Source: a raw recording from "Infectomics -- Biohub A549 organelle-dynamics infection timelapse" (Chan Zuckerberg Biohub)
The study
An archive of live A549 human lung adenocarcinoma cells carrying fluorescent reporters, filmed over time on Mantis, a correlative label-free and light-sheet microscope, with or without virus. With this marker there are 9 uninfected fields (well A1) and 45 dengue fields, MOI 5 (wells A2, A3, B1, B2, B3).

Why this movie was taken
It is one field of well B1 (dengue virus, MOI 5) from a systematic collection, not chosen for what it shows; it may be uneventful. Left: fluorescence, green = G3BP1 (cytosolic; gathers in stress granules), magenta = pAL40, a viral infection reporter. From general knowledge, not the record, such flavivirus sensors are anchored in the endoplasmic reticulum and move into the nucleus once cut by the viral protease. Right: label-free phase of the same field, one plane. 67 frames, 30 min apart, 5 to 38 h after infection (taking the archive's 'hours post perturbation' as the first frame); 0.227 µm per pixel. Fluorescence is a projection that may not span the whole cell depth, at gamma 0.7 and fixed contrast; bright parts can saturate. No bleaching, drift or focus correction. Fields of one well can overlap.

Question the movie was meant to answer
Do the distributions of G3BP1 and the infection reporter, and the cells' shape and number, change over time after dengue virus is added, and if so when and in which cells?

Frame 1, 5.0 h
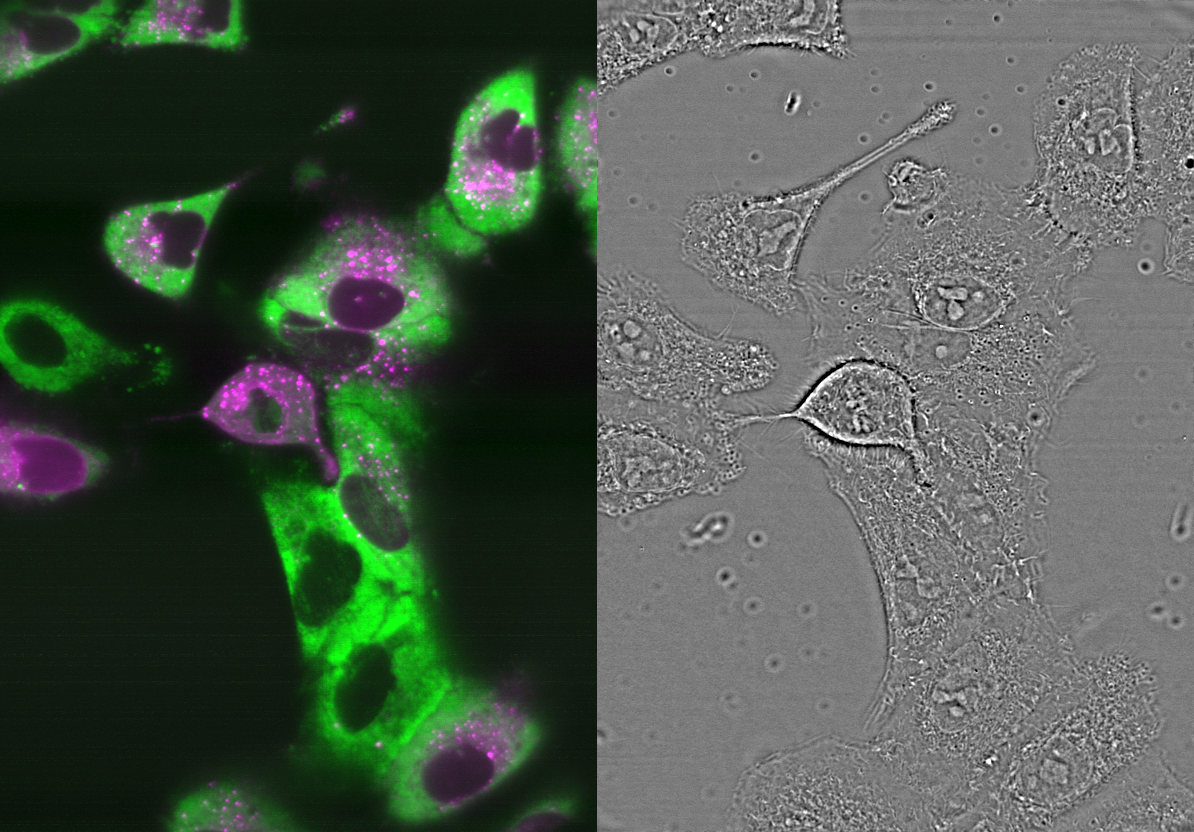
These A549 lung epithelial cells are being filmed early in a dengue infection, before the culture shows obvious damage, and at least one is dividing. In other work, dengue RNA is translated at the endoplasmic reticulum into a polyprotein, which the viral NS2B-NS3 protease helps cut, and replication compartments then form from those membranes. If pAL40 works like similar ER-anchored sensors, that protease frees it to enter the nucleus (PMC9640912). G3BP1 is an RNA-binding protein that condenses with stalled mRNAs into stress granules when translation initiation is blocked. Dengue and Zika viruses can suppress that response (PMC5225315), so the movie can ask whether granules form and whether they precede or follow protease activity.

At 5 h, G3BP1 is spread through the cytoplasm and excluded from nuclei, with no convincing stress granules. One compact, phase-bright cell rich in reporter is probably mitotic: its reporter and weak G3BP1 surround a zone that excludes both, which fits condensed chromosomes. Elsewhere the reporter is mostly cytoplasmic, in a haze and in perinuclear puncta, perhaps lysosomes or aggregates; nuclei hold roughly half the level around them, as expected of uncut sensor. The fullest nucleus is in a cell at the left edge. Several G3BP1-rich cells have almost no reporter in either compartment, so the sensor could not report infection in them. A rise within individual nuclei will be the test. Most cells remain spread and attached, with prominent nucleoli.

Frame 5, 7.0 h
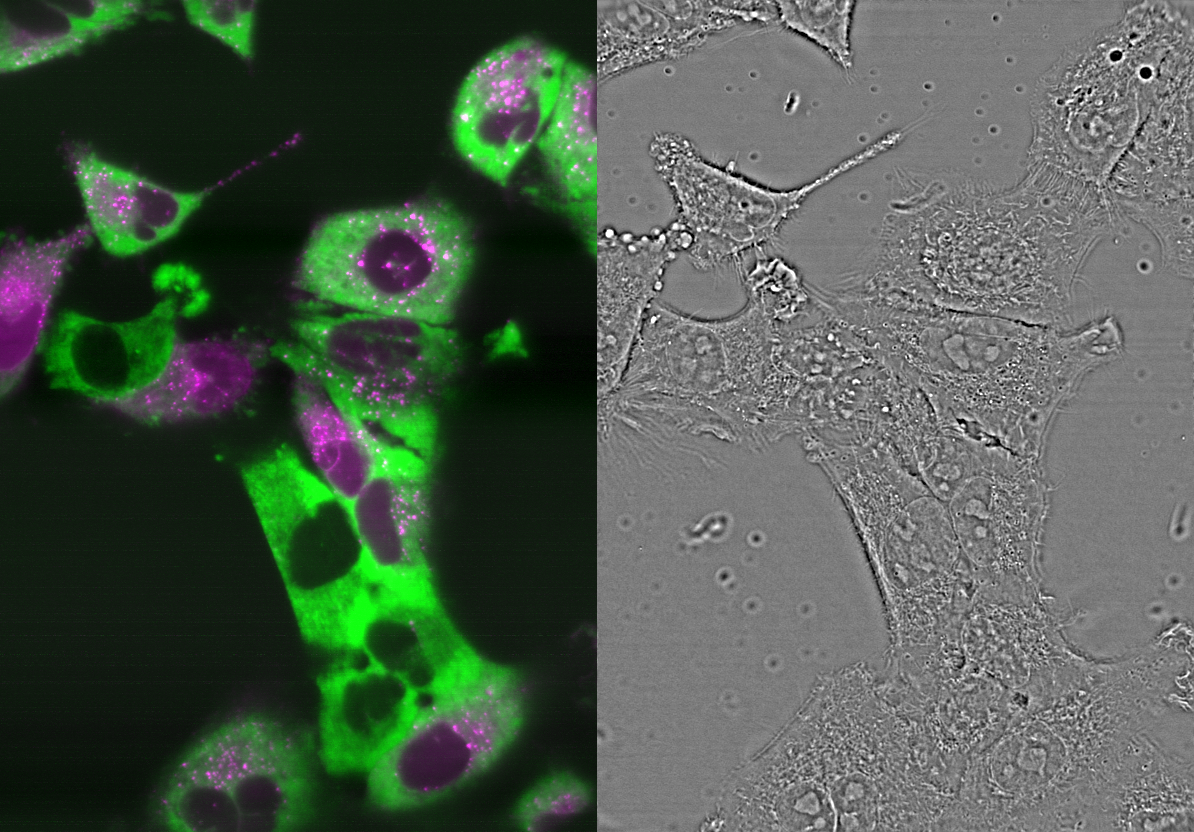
Two cells complete division in this interval, so the culture is still proliferating at 7 h. The compact, reporter-rich mitotic cell splits into two daughters by 5.5 h, which then flatten. A neighbour rich in G3BP1 rounds up at 6–6.5 h, with G3BP1 spreading into the former nuclear space, and by 7 h its daughters' nuclei exclude it again and are already lobed, so that lobing can arise as nuclei re-form after mitosis.

As the first pair's nuclei re-form, the reporter becomes concentrated in them from 6 h. The simplest explanation is re-import of a soluble reporter pool that mitosis had dispersed, so this rise alone does not show new protease cleavage. It does suggest the mother already held some soluble reporter: in uninfected cells of the same dataset, a dividing reporter-rich cell gives daughters with dark nuclei. Most other nuclei change little, but one non-dividing cell in the middle of the cluster goes from about 0.10 to 0.17 of full scale in nuclear reporter between 5 and 7 h, which may be the first sign of protease release. G3BP1 remains diffuse without convincing stress granules.

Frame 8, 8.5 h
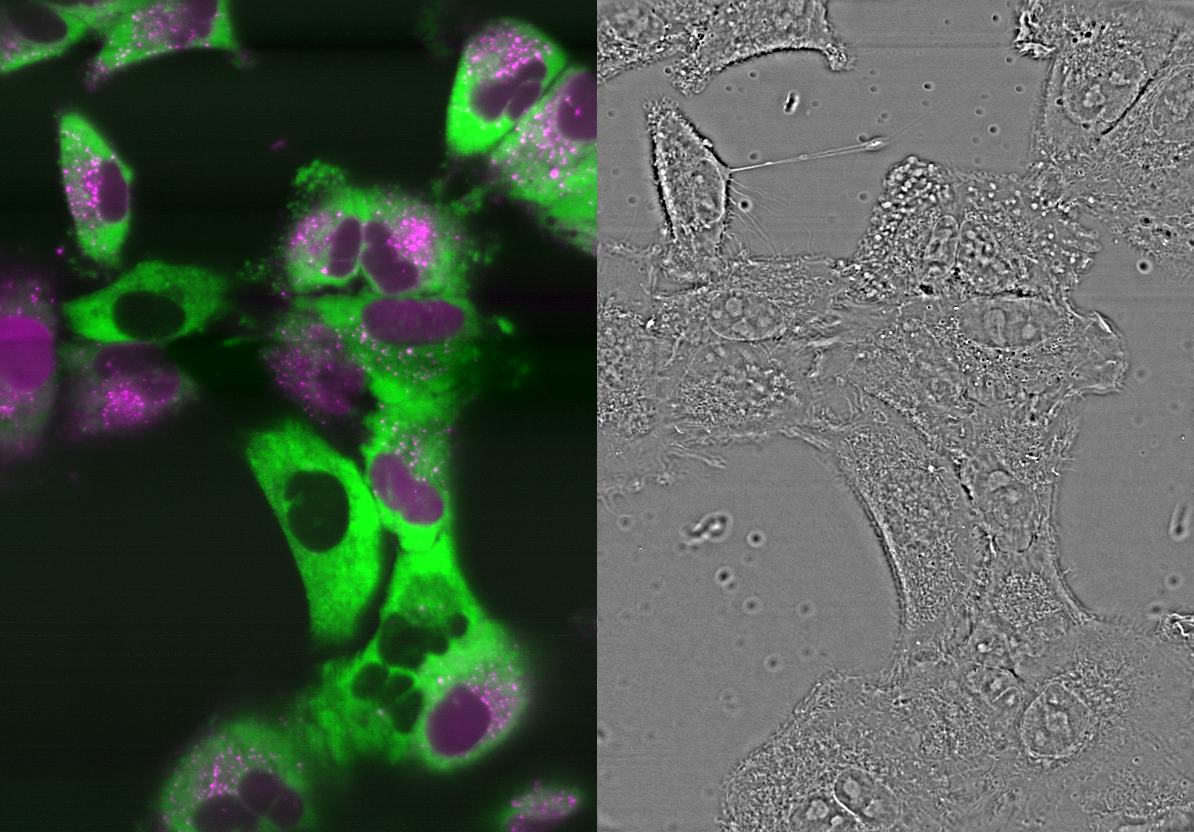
Nuclear reporter begins to climb in cells that are not dividing, which is what protease release from the ER would produce. The neighbour just below the dividing cell doubles its nuclear signal, from about 0.09 to 0.19 of full scale between 7 and 8.5 h. A cell in the middle of the cluster goes from 0.17 to 0.28, and a large cell at its lower end from 0.13 to 0.18. A shift of one nucleus relative to the light sheet could mimic this, but not easily in several cells at once. In other work, a similar sensor began entering nuclei about 8 h after dengue infection (PMC9640912). The G3BP1-rich cells keep reporter-free nuclei, but they have almost no reporter anywhere and so cannot show cleavage.

Another cell divides here, so the infected culture is still cycling at 8.5 h. The broad cell at the top of the central cluster rounds up by 7.5 h, held by a fringe of retraction fibres, with a bar-shaped zone excluding G3BP1 that is probably its metaphase plate. By 8 h two daughters have re-formed nuclei, and by 8.5 h they are flattening. Small G3BP1-containing spots around them match blebs in phase, so they are probably post-mitotic membrane blebs rather than stress granules. Reporter puncta are shared between both daughters, while their nuclei show only moderate reporter.

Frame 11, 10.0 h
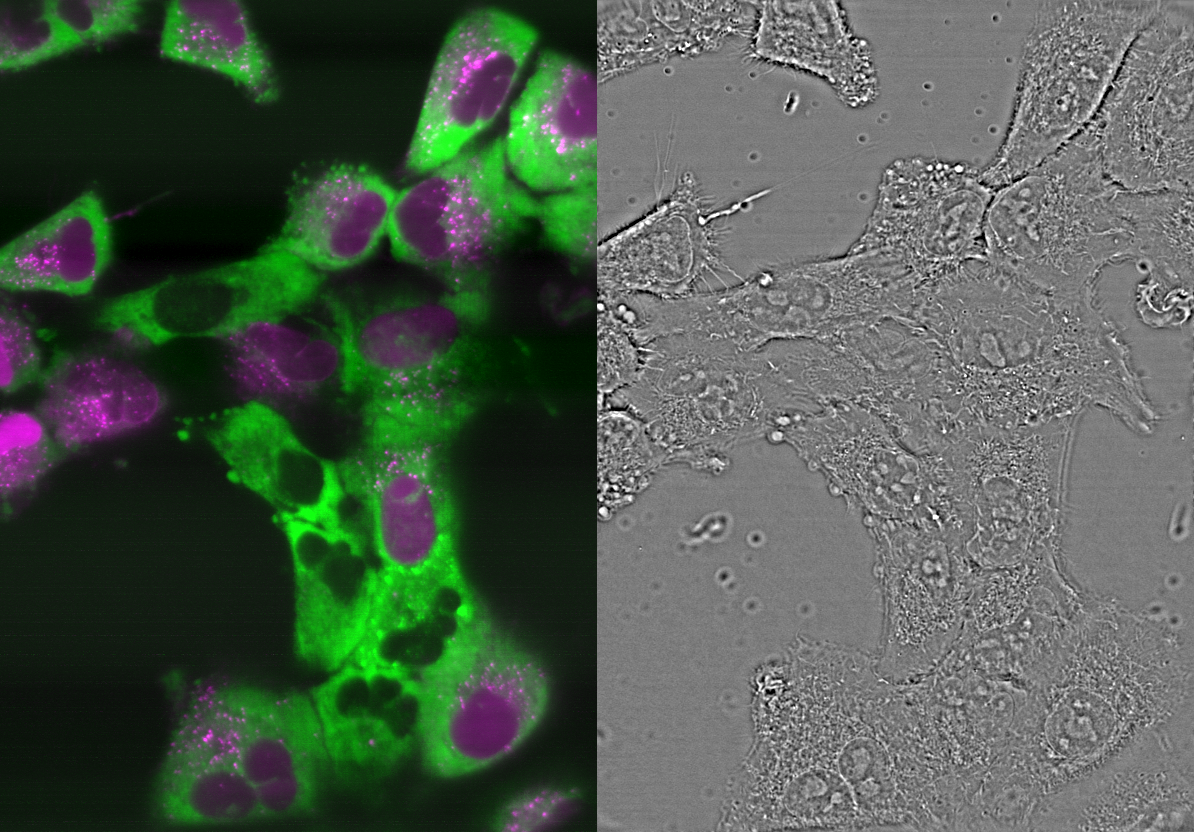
Reporter keeps moving into nuclei of cells that have not divided, so the early rise was not a flicker. The non-dividing cell below the 8 h sisters reaches about 0.26 of full scale by 9.5 h, nearly three times its 7 h level; its apparent dip at 10 h comes as G3BP1-containing cytoplasm overlies the nucleus, so geometry is likelier than loss of reporter. The large cell at the lower end of the cluster climbs without a dip, from 0.18 to 0.27. By 10 h the typical measurable nucleus has drawn level with its cytoplasm or passed it, whereas nuclei in uninfected fields stay dimmer than theirs.

Two more cells divide between 8.5 and 10 h. The G3BP1-rich cell with almost no reporter rounds up by 9 h, its G3BP1 filling the former nuclear space around faintly excluded chromosomes; by 9.5 h it is two blebbing daughters. With so little sensor to begin with, their dark nuclei say nothing about cleavage. The strongly reporter-positive cell at the left edge is a rounded pair at 9.5 h with reporter dispersed, and by 10 h it is intense in what are probably the re-formed nuclei. Re-import of an already soluble pool into small daughters explains part of this, and continuing cleavage may add to it.

G3BP1 beads trailing the new daughters match phase blebs. Bright G3BP1 patches around the lobed nucleus could be cell overlap and need to persist before I would call them granules.

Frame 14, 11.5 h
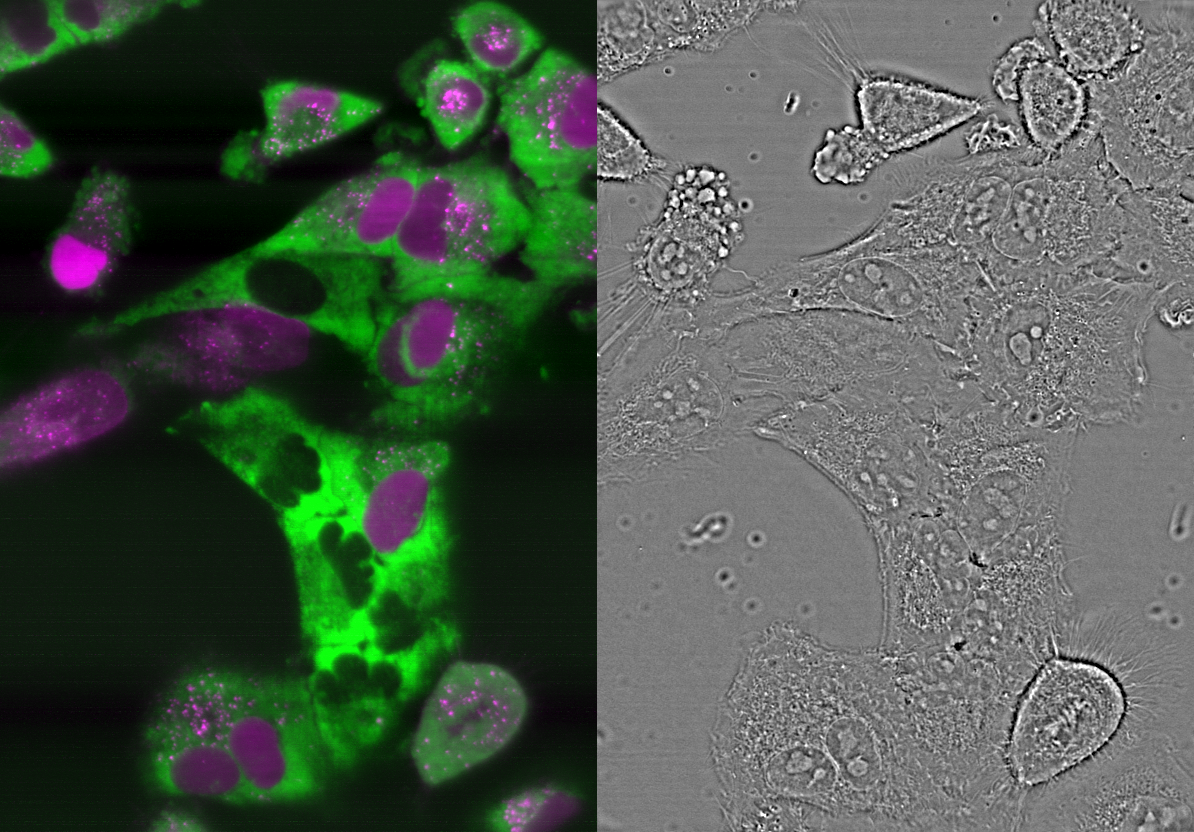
Nuclear reporter now clearly exceeds cytoplasmic reporter in most cells that express it: the typical measurable nucleus goes from about 1.3 to about 2.7 times its surroundings between 10 and 11.5 h. Non-dividing cells share in this, including the large binucleate cell, whose nuclear reporter nearly doubles. Nuclei of uninfected cells stay at or below their cytoplasm, so viral protease activity is the likeliest cause.

Division continues alongside. The reporter-rich cell at upper right begins to compact at 10.5 h, is pinched by cytokinesis at 11 h with its reporter dispersed, and by 11.5 h is two daughters with reporter gathered again in and around re-forming nuclei. The large cell at the bottom of the cluster then rounds up on retraction fibres: its nuclear reporter spreads, G3BP1 enters the former nuclear space, and phase shows a chromosome bar. Both fit dispersal and re-import of a pool that was at least partly cleaved.

One left-edge daughter migrates in with an intense nucleus, about four times its 5 h level at that edge, little G3BP1 and a blebbed rear. Its signal lasting over an hour after division makes compactness a less complete explanation; a large cleaved pool is likely. A G3BP1-filled fold, probably cytoplasm, now crosses the nucleus below the 8 h sisters as its reporter brightens again.

G3BP1-rich neighbours with lobed nuclei still lack reporter in both compartments. Broad G3BP1 patches persist where these cells crowd, suggesting thick or overlapping cytoplasm rather than stress granules.

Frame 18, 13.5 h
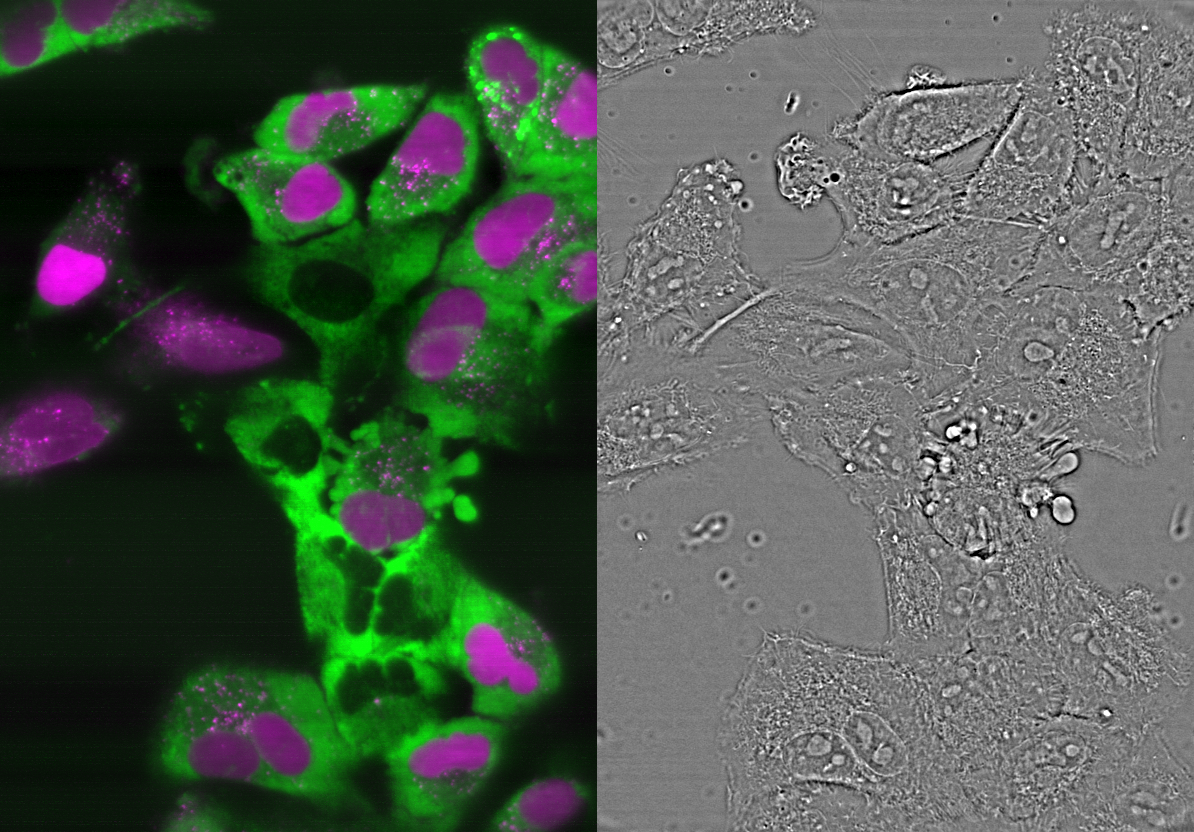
Nuclear reporter continues to climb in cells well away from mitosis. The two sisters from the 8 h division separate after 12 h, and both nuclei reach about 0.53 of full scale by 13.5 h, long after mitotic re-import should be complete; the binucleate cell also gains. As nuclei fill, the cytoplasm empties: the typical nucleus now holds about five times its surroundings, against 2.7 times at 11.5 h. Such redistribution argues against a field-wide intensity change and fits release of an ER-anchored sensor. Compaction of the sister that moves away may concentrate signal in it. The mitotic cell at the bottom of the cluster is two daughters by 12 h; their nuclear reporter is strong by 12.5 h and persists.

One G3BP1-rich cell with a reporter-positive nucleus abruptly contracts between 13 and 13.5 h, extruding G3BP1-filled blebs with matching phase profiles. It is the mid-cluster cell whose nucleus began to fill by 7 h. No mitotic chromosomes are seen and the nucleus still holds reporter, so this could be early apoptosis or a transient contractile burst. Whether infection caused it is unknown.

At upper right, a recently divided daughter gathers bright G3BP1 bodies, mostly at its margin, from 12.5 h. Its surface also looks beaded in phase, so blebs remain likelier than stress granules, but it deserves following.

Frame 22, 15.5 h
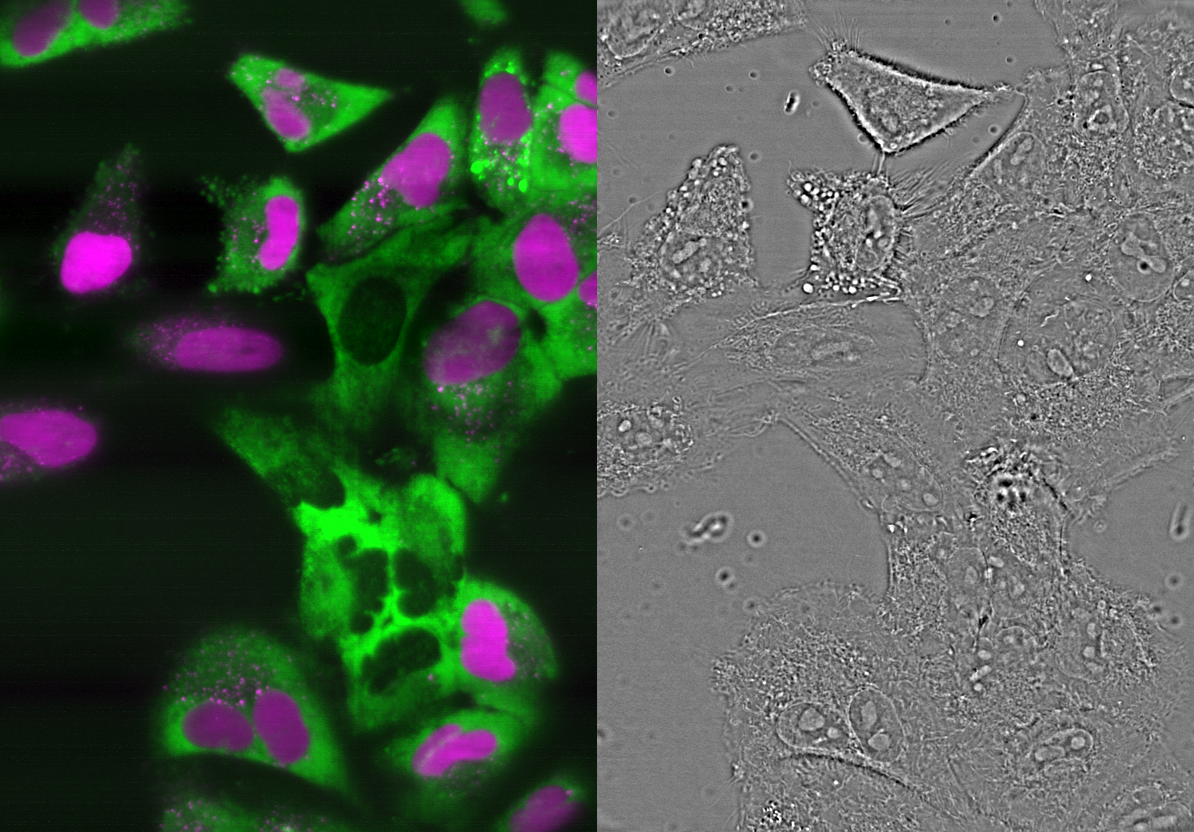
The cell that was blebbing at 13.5 h has died: by 14 h its cytoplasmic G3BP1 and reporter puncta are gone, leaving a dim, nucleus-like remnant that fades into phase-dark debris. Such abrupt loss suggests membrane rupture, so a transient contractile burst is ruled out. Its nucleus had already gathered reporter, so it was probably infected, but that does not prove infection killed it; its neighbours stay intact.

Two non-dividing, G3BP1-poor cells on the left gain smoother, brighter nuclear reporter by 15.5 h while the haze and puncta around them thin. Protease release is likely, though focus could sharpen the signal. One sister from the 8 h division contracts onto retraction fibres, its nucleus bending and brightening, so compaction contributes there. Another cell at the right edge disperses its reporter by 14.5 h, then shows bright nuclei at 15.5 h, consistent with division and re-import.

The upper-right daughter's G3BP1 bodies have persisted for three hours and now cluster at its lower end, while its margin no longer looks strongly beaded in phase. Brief blebs fit less well; stress granules or other aggregates remain possible, in this cell only.

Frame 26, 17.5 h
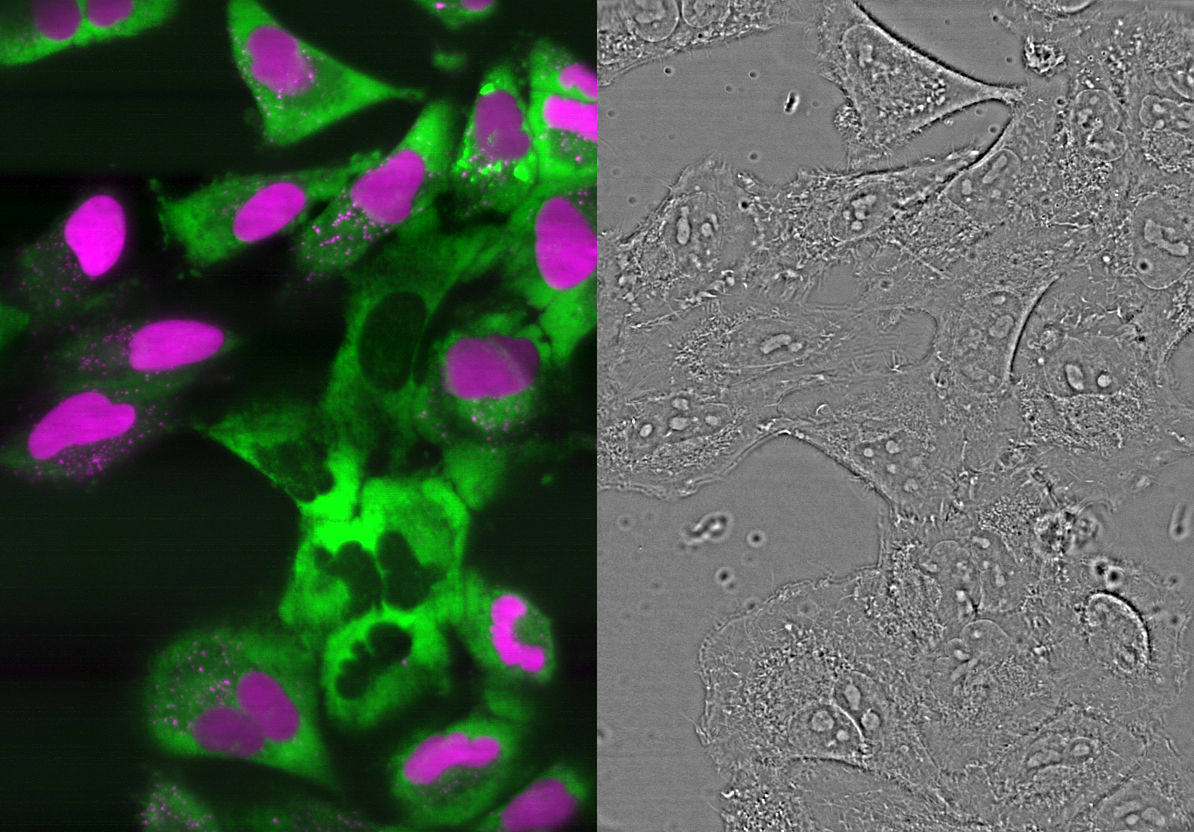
Nuclear reporter keeps building in non-dividing cells, extending the protease signal to cells that responded late. The two G3BP1-poor cells on the left brighten at every half-hour step from 15.5 to 17.5 h, by about 1.4-fold and nearly 2-fold, without rounding up. Mitotic re-import explains this poorly, and a focus shift would hardly be so steady in both. The central G3BP1-rich nucleus nearby stays dark, but that cell carries almost no sensor. I see no clear mitosis in this interval.

The contracted sister from the 8 h division re-spreads by 16 h and elongates by 17.5 h, yet its straightened nucleus stays bright, so compaction was not the main source of its reporter.

Beside the lobed cluster, a strongly reporter-positive nucleus folds into a crescent around G3BP1-containing cytoplasm, beneath a curved phase-bright ridge. Mechanical deformation is likely; reporter-free neighbours are lobed too, so shape alone does not mark infection.

The upper-right daughter's G3BP1 bodies persist after five hours but shift and become fewer, perhaps coalescing aggregates. Elsewhere G3BP1 stays diffuse, so reporter accumulation proceeds without a general stress-granule response.

